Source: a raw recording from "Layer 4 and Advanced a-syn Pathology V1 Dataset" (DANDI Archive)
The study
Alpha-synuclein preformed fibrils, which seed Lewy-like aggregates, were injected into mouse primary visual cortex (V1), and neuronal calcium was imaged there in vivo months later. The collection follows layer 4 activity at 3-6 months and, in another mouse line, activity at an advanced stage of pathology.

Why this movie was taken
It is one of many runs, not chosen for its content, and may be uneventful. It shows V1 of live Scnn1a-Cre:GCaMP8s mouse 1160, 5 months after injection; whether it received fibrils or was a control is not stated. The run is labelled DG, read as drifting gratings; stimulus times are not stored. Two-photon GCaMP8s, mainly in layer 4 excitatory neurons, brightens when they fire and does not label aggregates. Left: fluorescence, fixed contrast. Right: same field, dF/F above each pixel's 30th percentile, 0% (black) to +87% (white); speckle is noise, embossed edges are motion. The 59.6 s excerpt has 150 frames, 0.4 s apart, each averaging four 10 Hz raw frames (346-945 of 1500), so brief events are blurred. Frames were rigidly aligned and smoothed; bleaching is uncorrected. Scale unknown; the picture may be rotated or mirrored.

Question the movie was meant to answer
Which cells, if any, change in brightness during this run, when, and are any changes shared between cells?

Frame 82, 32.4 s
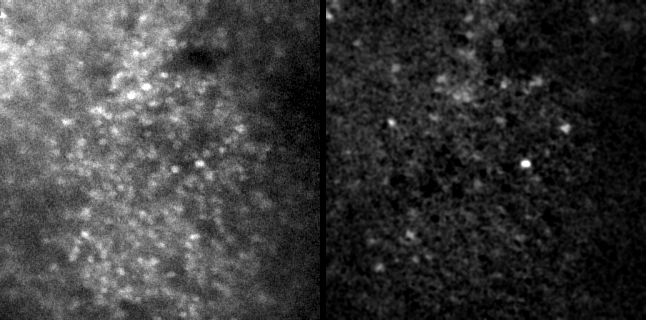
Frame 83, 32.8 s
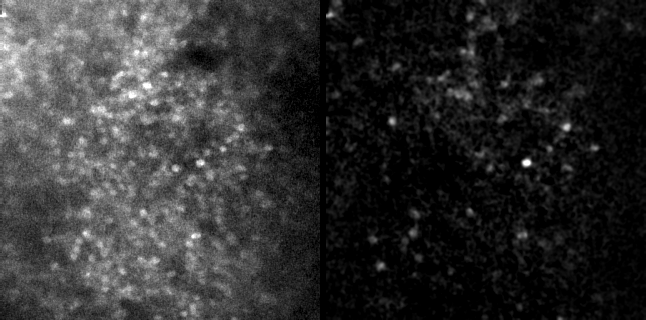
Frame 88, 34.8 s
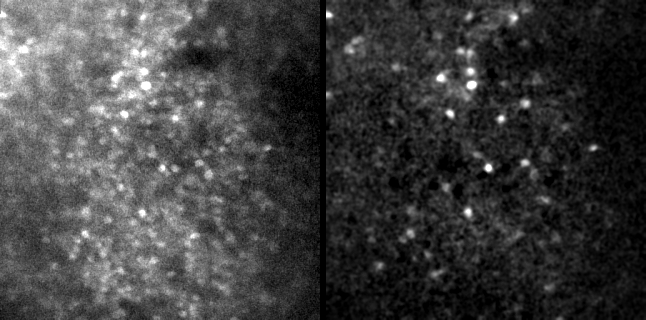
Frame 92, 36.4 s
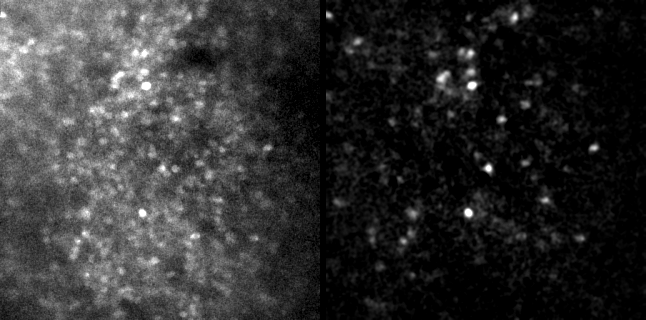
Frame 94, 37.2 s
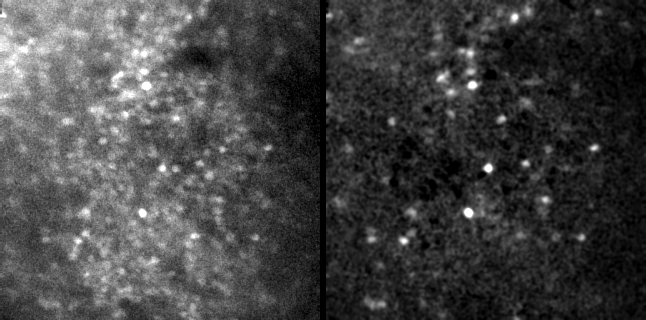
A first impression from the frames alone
Soma-sized sites fall below their own baseline, and several match cells that are strongly active at other times. Seen: at 32.4-37.2 s dark, soma-sized holes appear in dF/F. By position in the close-ups, one falls on the left-central neuron that fires at 12-22 s and again from about 44 s, one on or beside its adjacent partner, and one on the cell just below the central neuron. Earlier notes recorded the holes but not this match. The holes coincide with strong activity in the chain left of the vessel and in nearby central cells. Inference: these neurons may have lost tonic firing, for example through inhibition while a competing ensemble was active. Alternatively, a small depth change moved them partly out of the plane. Long active periods may also raise a cell's 30th-percentile baseline and make its ordinary rest look negative.

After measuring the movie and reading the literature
Steadily bright neurons dim together while others fire
Twelve of 271 nerve cells measured in one mouse's visual cortex dimmed together for roughly ten seconds while 22 others brightened, most likely a shared drop in their firing, although a slight shift in imaging depth at the start cannot be excluded.

The main test of the reading, matching frames to a z-stack, cannot be run, and stimulus, running and pupil records are absent. My first focus control was also flawed (below). So the dimming is established, and its cause is inferred.

The first reader's observation holds. The dark spots at frames 82-94 lie on somata, including the left-central neuron, its probable partner and the cell below the central neuron. Twelve of 271 somata fell more than 15%. All twelve fell in raw fluorescence, by a median of 20%, while their neuropil rose slightly. Nine were low at once, where shuffled traces rarely exceed five. Most slid down around frames 68-76 and returned one by one at 96-117.

Is it below rest? Partly a matter of definition: -13% against the 30th percentile, nil against the 10th, which the episode itself fills. Yet 10 of 12 cells lie below their own quietest stretch outside the event (median -13%), and none of 92 other blocks goes beyond -3.4%.

Firing or optics? The onset falls on motion-blurred frames. The earlier quiet-pixel control chose pixels using the event itself. Chosen without it, the texture does change at frame 73 and only partly returns. Against a depth shift, none of 57 steady neighbours fell more than 10% and their brightness contrast does not predict the change. A pause in firing is likelier (0.65) than a depth shift (0.2).

In one further run of the same field, nine of the twelve cells were found again and covary slowly, above matched nulls. Removing shared signals halves this to 0.16. Outside the event in the main clip they covary weakly (0.12 against 0.06), and 0 of 5 other movies has significant mass dimming. Competition with the bright set is not upheld: -0.25 outside the event, within chance in the second run.

Could processing have made it? Clipping at zero and the percentile baseline made the holes look absolute and set when they show. Averaging four frames blurs the onset but cannot make a ten-second fall. Rigid alignment leaves 0.1-0.2 px and cannot correct depth. The excerpt was fixed beforehand, but its percentiles describe only these 60 s, and the frames outside it were not seen.

No source paper was found. The nearest opened is PMC11015011: layer 2/3 V1 neurons silenced as others fire, fast and stimulus-locked. What is left as new is one slow event in mainly layer 4 cells. PMC7815594 covers negative deflections from tonic cells. Nothing here bears on alpha-synuclein.

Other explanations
1. Depth (z) shift at the blurred frames 72-74: about 0.2. For: onset coincides with the blur; all-pixel and unbiased quiet-pixel similarity both step there and only partly return; several recoveries follow seconds later. Against: 0 of 57 steady neighbours fell >10%, no contrast dependence, staggered recovery. It would have to affect active cells selectively.
2. Baseline effect alone (active cells have a raised 30th percentile): about 0.1 as the whole explanation, certainly part of it. For: the hole vanishes against the 10th percentile, which this episode itself sets. Against: 10 of 12 cells fall below their own quietest stretch outside the event, and no non-event block matches this.
3. Display effect (field brightens, non-rising cells look dark): decides when holes are visible, does not explain the raw falls. About 0.03.
4. Sideways misregistration: about 0.02 (tile displacement 0.1-0.2 px).
5. Active inhibition by the co-active ensemble, a sub-case of the best explanation: about 0.15; not upheld outside the event.
6. Arousal or movement, or a stimulus change, withdrawing drive (sub-cases): plausible, untestable here.
7. Fibril pathology: untestable; injection status unknown.

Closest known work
Nearest opened: PMC11015011 (passages; a check found no match for its extra terms). Layer 2/3 of awake mouse V1 during drifting gratings; 'offsemble' neurons are inactivated while an 'onsemble' is active, with faster calcium decay. Same: in V1 one set falls as another rises. Differs: layer 2/3, stimulus-locked, repeated, within about 0.4 s. Left as new: a single slow (about 10 s) event in mainly layer 4 cells, and slow covariation of 9 of those cells in a second run.
PMC7815594 (passages opened): tonic firing raises GCaMP baseline so inhibition shows as negative deflections; names V1. Same logic; its keywords and tests are zebrafish and simulated data.
PMC8643497 (passages opened): fibril-seeded mice, layer 2/3 somatosensory cortex, raised activity and whisking-related synchrony; no such dips in the passages read.
PMC7092962 (not opened; abstract opening): V1 responsiveness rises down to layer 4; no dips mentioned there.

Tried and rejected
- Quiet-pixel control of a check withdrawn as partly circular; the corrected version is ambiguous and leans towards some image change at frame 73.
- Competition with the bright ensemble as a standing relation: not upheld outside the event or in the second run.
- Recurrence of mass dimming: 0 of 5 other movies.
- Within the main movie but outside the event the 12 dimmers covary only weakly (mean r 0.12, all cells 0.06).
- Cross-run covariation: the first null was not variability-matched; it held with matched nulls, but falls to r 0.16 (p 0.001) after removing all-cell mean, sharpness and brightness, and the group mean tracks global brightness at -0.46 and the all-cell mean at 0.47. The fast component is not significant (p 0.14).
- The group mean in the main movie outside the event correlates 0.33 with image sharpness, which counts mildly for focus.
- Sideways motion and a uniform defocus: not supported.

